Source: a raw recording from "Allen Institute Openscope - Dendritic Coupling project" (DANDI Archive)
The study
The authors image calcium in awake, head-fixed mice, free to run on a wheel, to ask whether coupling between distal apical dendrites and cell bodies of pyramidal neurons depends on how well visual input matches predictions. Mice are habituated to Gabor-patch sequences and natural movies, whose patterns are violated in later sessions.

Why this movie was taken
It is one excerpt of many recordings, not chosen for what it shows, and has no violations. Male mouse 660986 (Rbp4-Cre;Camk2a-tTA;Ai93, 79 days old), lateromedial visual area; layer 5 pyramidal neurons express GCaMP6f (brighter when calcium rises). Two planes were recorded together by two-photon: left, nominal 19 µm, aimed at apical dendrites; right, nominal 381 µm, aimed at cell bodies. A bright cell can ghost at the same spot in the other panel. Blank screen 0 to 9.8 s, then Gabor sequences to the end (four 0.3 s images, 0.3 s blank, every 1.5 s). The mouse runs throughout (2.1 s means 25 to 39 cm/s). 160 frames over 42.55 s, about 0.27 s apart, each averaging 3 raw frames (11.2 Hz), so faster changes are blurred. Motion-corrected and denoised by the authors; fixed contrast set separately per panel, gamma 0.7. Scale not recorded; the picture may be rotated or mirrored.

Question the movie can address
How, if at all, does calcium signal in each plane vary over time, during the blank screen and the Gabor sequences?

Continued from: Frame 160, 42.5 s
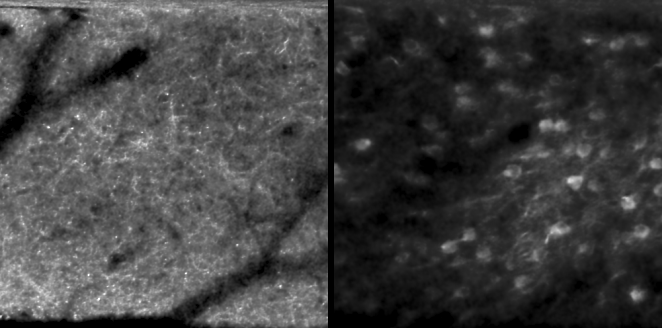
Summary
Layer 5 pyramidal neurons receive deep inputs near the soma and long-range feedback in the tuft, and spikes or dendritic calcium events can link the two. GCaMP6f shows brief, sparse activity moving among a few cells and branches. Before the blank screen (0 to 9.8 s), somata and groups of tuft branches flare (0.3, 4.3 s), then thin out by 8.6 s although the mouse keeps running. Just after the first Gabors, many tuft branches light up together (10.2 s). They split into two groups, one persisting with a strongly active edge soma at 11.0 s. Later sequences recruit smaller groups, for example at 12.0, 13.4, 17.1, 22.5 and 32.9 s. Several cells recur: two somata fire together at 15.5, 24.6 and 30.5 to 30.8 s, the last two with little tuft activity. Tuft branches usually fade before somata, as in V1 layer 5 neurons (PMC6974354). By 42.5 s the tuft plane is quiet while one soma ignites.

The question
The movie answers this partly. Calcium varies in both planes as transients in a few cells and branches, during the blank as well as the Gabors. Background signal steps up at the first Gabors and stays modestly above its late-blank level. The tuft event at 10.2 to 11.0 s is the best candidate for a population onset response and is never matched in size, though tuft groups also ignite spontaneously. In a recording from the same mouse two days earlier, tuft activity also jumped at the first Gabors; two recordings from other mice showed no such jump. Some stimulus timing is repeatable: one short deep process fires in seven of 22 sequences, always beginning 0.2 to 0.5 s after onset and never in the blank, and background in that part of the plane pulses with the same delay. One soma fires four strong bursts, all late in a sequence. Most cells show no evident locking. Joint activity and mismatches (24.6, 28.9 s) both occur; without traced identities they cannot measure coupling, and with no violations they cannot test prediction.

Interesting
First, two tuft branches repeatedly rise with particular somata. One does so in both of its soma's bursts (3.2 s in the blank, 11.2 s with Gabors). A far-side dendrite joins four of a soma's six bursts (14.2, 15.3, 30.8, 34.5 s) but not those at 20.1 and 24.6 s. The repeats are clear; one neuron with bursts that sometimes fail to invade the tuft is a guess that fits other layer 5 work (PMC6974354), and shared input is the alternative. Tracing each branch to its soma would decide.

Second, deep processes flare without their neighbouring soma, one at 13.9, 19.3, 22.5 and 42.3 s but not when the soma it touches fires hardest. They are probably dendrites of other cells crossing the plane, though local dendritic events are possible. The flares are clear; their origin is not. Volumetric imaging would decide.

Third, a few somata stay bright throughout, with little visible bursting. Strong sensor expression, high resting calcium or steady firing could explain this. The steadiness is fairly certain. Cell-attached recording, with a calcium-insensitive label or lifetime-based calcium imaging, would separate these.

